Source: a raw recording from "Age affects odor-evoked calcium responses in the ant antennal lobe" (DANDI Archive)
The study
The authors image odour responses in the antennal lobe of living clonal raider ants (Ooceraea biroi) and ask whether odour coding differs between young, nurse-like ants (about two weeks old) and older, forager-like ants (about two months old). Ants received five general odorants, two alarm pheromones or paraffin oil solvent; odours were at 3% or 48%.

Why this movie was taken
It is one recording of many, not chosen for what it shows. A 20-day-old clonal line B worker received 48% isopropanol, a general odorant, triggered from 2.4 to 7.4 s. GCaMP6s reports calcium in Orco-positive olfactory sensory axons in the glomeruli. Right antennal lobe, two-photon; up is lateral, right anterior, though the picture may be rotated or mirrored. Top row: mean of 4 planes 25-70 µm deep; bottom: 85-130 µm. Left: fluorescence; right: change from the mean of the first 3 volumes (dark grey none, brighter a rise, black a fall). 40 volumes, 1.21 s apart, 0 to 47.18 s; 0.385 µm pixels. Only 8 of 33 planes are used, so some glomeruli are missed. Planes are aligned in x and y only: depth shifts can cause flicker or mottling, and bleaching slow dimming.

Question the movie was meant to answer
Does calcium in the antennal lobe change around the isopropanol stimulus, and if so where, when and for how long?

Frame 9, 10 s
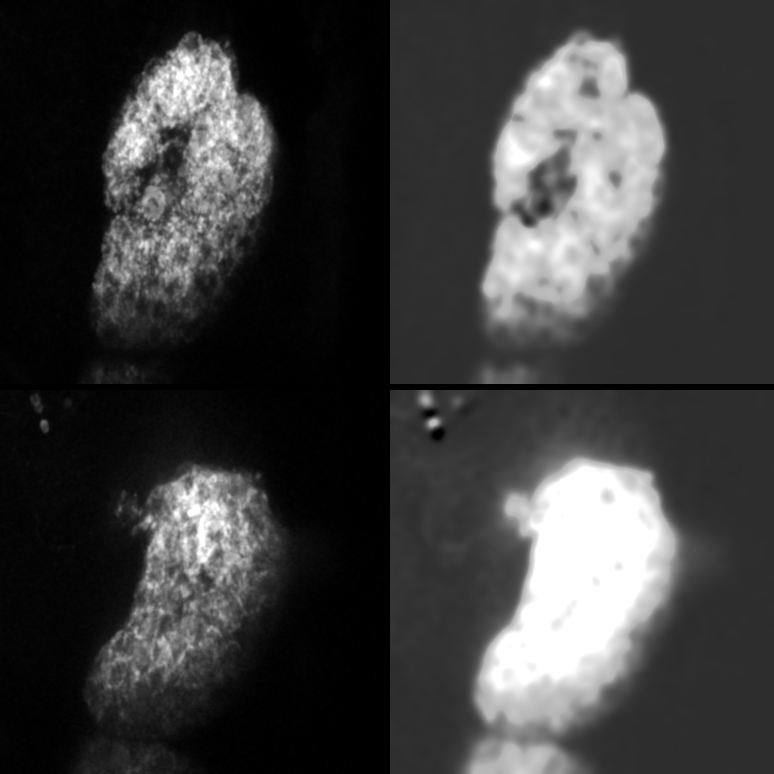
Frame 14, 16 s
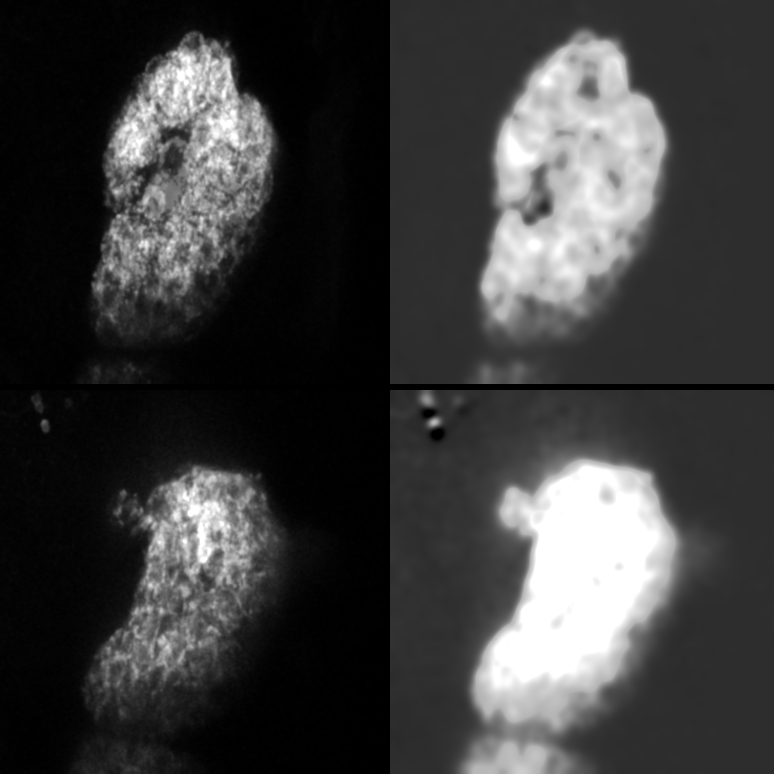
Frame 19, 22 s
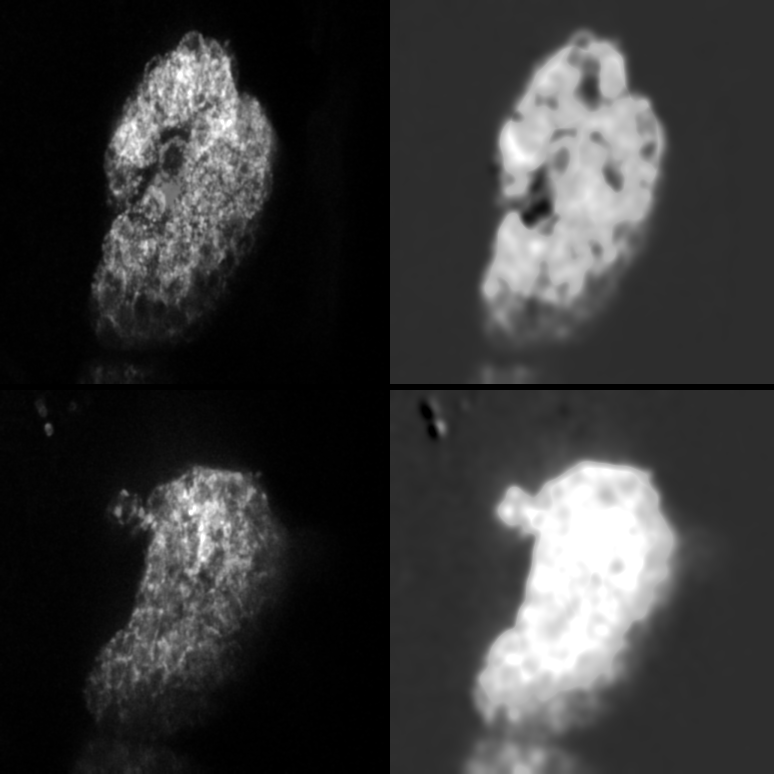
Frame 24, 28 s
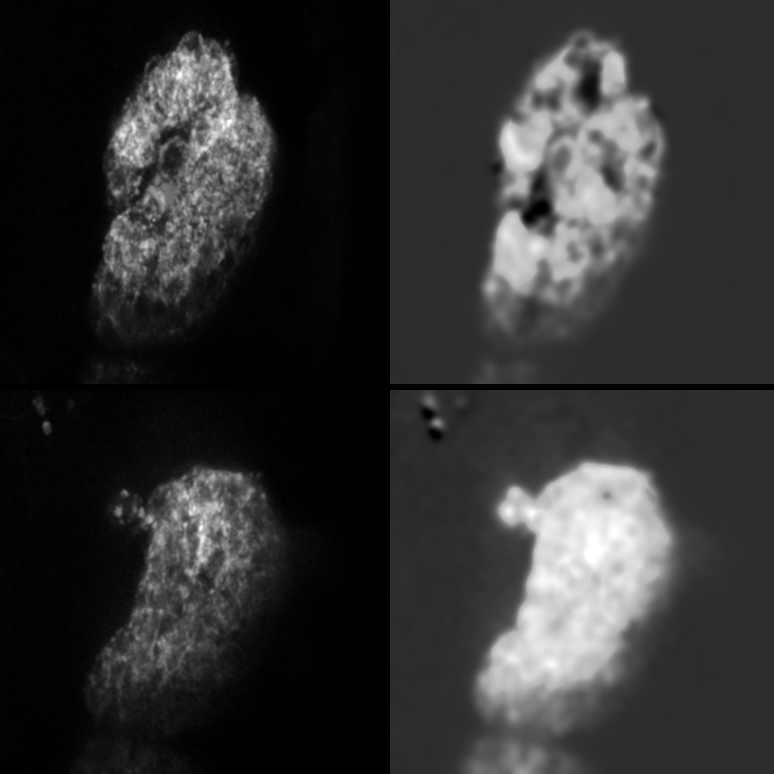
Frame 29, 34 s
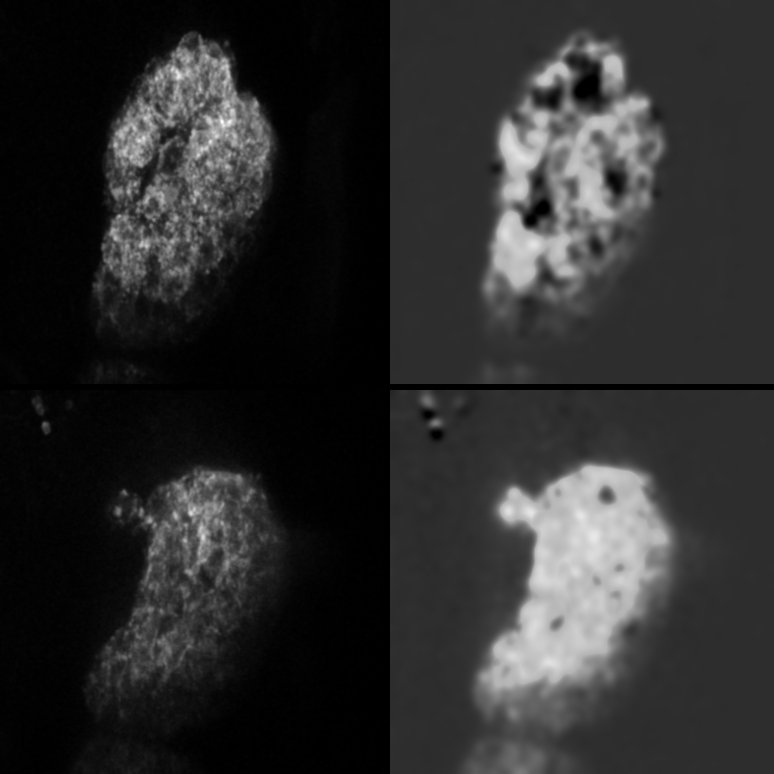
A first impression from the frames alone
A separate cluster of labelled structures responds late and slowly, out of step with the adjacent lobe. Seen: the cluster is faint at 8 s and clear at 10 s. It gains until about 19-21 s while its neighbours already fall, then stays the strongest deep signal to the end, resolving into several small round units. Light spread from the neuropil cannot explain a later peak, and bleaching cannot explain a continuing rise. Inference: it may be a small glomerular group with slower receptor neurons, terminals under different presynaptic control, or an axon bundle cut in cross-section. A uniform odour tail would not by itself give this different course, unless these receptors are much more sensitive to the falling concentration.

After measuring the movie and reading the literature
A satellite ring brightens late, seen once
In one of two recordings of the same ant smelling strong isopropanol, a small isolated ring of smell-nerve endings brightened later than the neighbouring smell centre and stayed bright longer, but brain movement could have produced the late peak, and the other recording showed nothing at that spot.

Two tests this claim needs could not be run: following the ring through all 33 planes, and solvent or low-dose trials. The one available replicate came out against it, at an imperfect depth match.

Beside the deep part of the lobe sits a ring of bright puncta about 12 um across, tied to the neuropil by a stalk. It looks like a glomerulus standing apart, but that is inference. In this trial the lobe starts to brighten at 5-6 s and peaks at 12-14 s. The ring reaches a tenth of its maximum at 7.9 s, later than 244 of 244 deep lobe positions, peaks near 20 s at +480%, and falls to half at 41 s when all 244 have done so by 34 s. Light spread is not the cause, because the puncta brighten against their own surround. It is strongest at the end only in relative terms.

The late peak is not secure. The ring's fine pattern departs from baseline at 10-13 s and comes back by 17-22 s; a reference bead brightens and returns; puncta step up as the pattern shifts. The panel averages four planes 15 um apart, about the ring's own size, so a small depth movement matters: losing some 40-50% of its signal for a few volumes would turn the stalk's time course into this late peak. Nor is lateness rare. The same index flags a patch in this movie's upper planes and at least one region in 4 of 4 other movies tested, and one lobe-edge spot also peaks late.

Two features resist that account. At 5-7 s the ring matches its baseline appearance but is silent while the lobe core climbs. And in the steadiest frames, 17-30, it decays with a time constant of 37 s against at most 22 s at 244 lobe points; focus would have to become better than at baseline to do this.

It appeared in 1 of 2 isopropanol trials of this ant and 0 of 5 other movies opened. In the replicate the lobe core rose 143% and the site stayed flat. Heptanol moved neither site nor lobe. Sites in three other ants were matched only by eye.

The best account is a real, slowly decaying activation of a satellite structure in one strong trial, with movement exaggerating or creating the late peak. Receptor kinetics, presynaptic control, lingering odour and spillover are all untested.

The source text read describes broad isopropanol responses in young ants but no such structure. Variable and prolonged glomerular time courses are known from Camponotus projection neurons and fly sensory axons. What remains new is one unreplicated instance.

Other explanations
1. Depth movement makes the late onset and peak; true response is neck-like, perhaps with slow decay. For: items a-c in the observation. Against: at 4.8-7.3 s the pattern matches baseline yet the ring is silent; the slow decay would need better-than-baseline focus. About 35%.
2. Secondary recruitment from an over-excited lobe. For: 1 of 2 trials, the one with the larger core response (+396% against +143%); onset order core 5.2, neck 6.5, rosette 7.9 s. Against: ordinary sensitivity differences give the same order; replicate depth differs; no mechanism tested. About 6%.
3. Axon bundle in cross-section rather than a glomerulus: ring and stalk argue against, not excluded. About 5%.
4. Light spread: excluded as main cause; explains only the first 10-20%. About 2%.
High threshold alone predicts late on, early off, so does not fit.

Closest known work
Nearest, opened (passages): PMC2841603, Camponotus ant glomeruli. Same: time to maximum varies by glomerulus and odour, some peaks follow stimulus end, some have a prolonged tonic part. Differs: projection neurons, 1 s pulses, sub-second lags. Left as new: only that a spatially separate structure with sensory-axon label may do this over tens of seconds in a clonal raider ant, in one trial.
Opened (passages): PMC5960692, Drosophila receptor-axon calcium classed as on, off or prolonged by glomerulus and odour. Differs: species, odours, no satellite.
Opened (passages): PMC3499765, Drosophila sensory neuron timing depends on receptor type; much shorter delays, spikes.
Opened: PMC11265976, the source; broad isopropanol responses in young ants, no such structure in the text read.
Not opened (abstract opening only): PMC4994068, presynaptic GABA receptors shape fly terminals' responses to sustained intense odour.

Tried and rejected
Light spread: rejected by puncta-minus-surround contrast. Saturation: up to 466 deep-panel pixels, but rosette intensity is well below ceiling. In-plane drift: rosette shifts 2 px or less; tracked puncta stay late. Uniqueness of lateness: rejected as a general claim, since other late regions exist in this and 4 of 4 other movies. Focus loss: not rejected for the late peak, disfavoured for the slow decay. Averaging: each panel is a mean of 4 planes 15 um apart, about the size of the ring, so it could fall between planes; the projection could have produced part of the time course. Atlas identification: no atlas found.

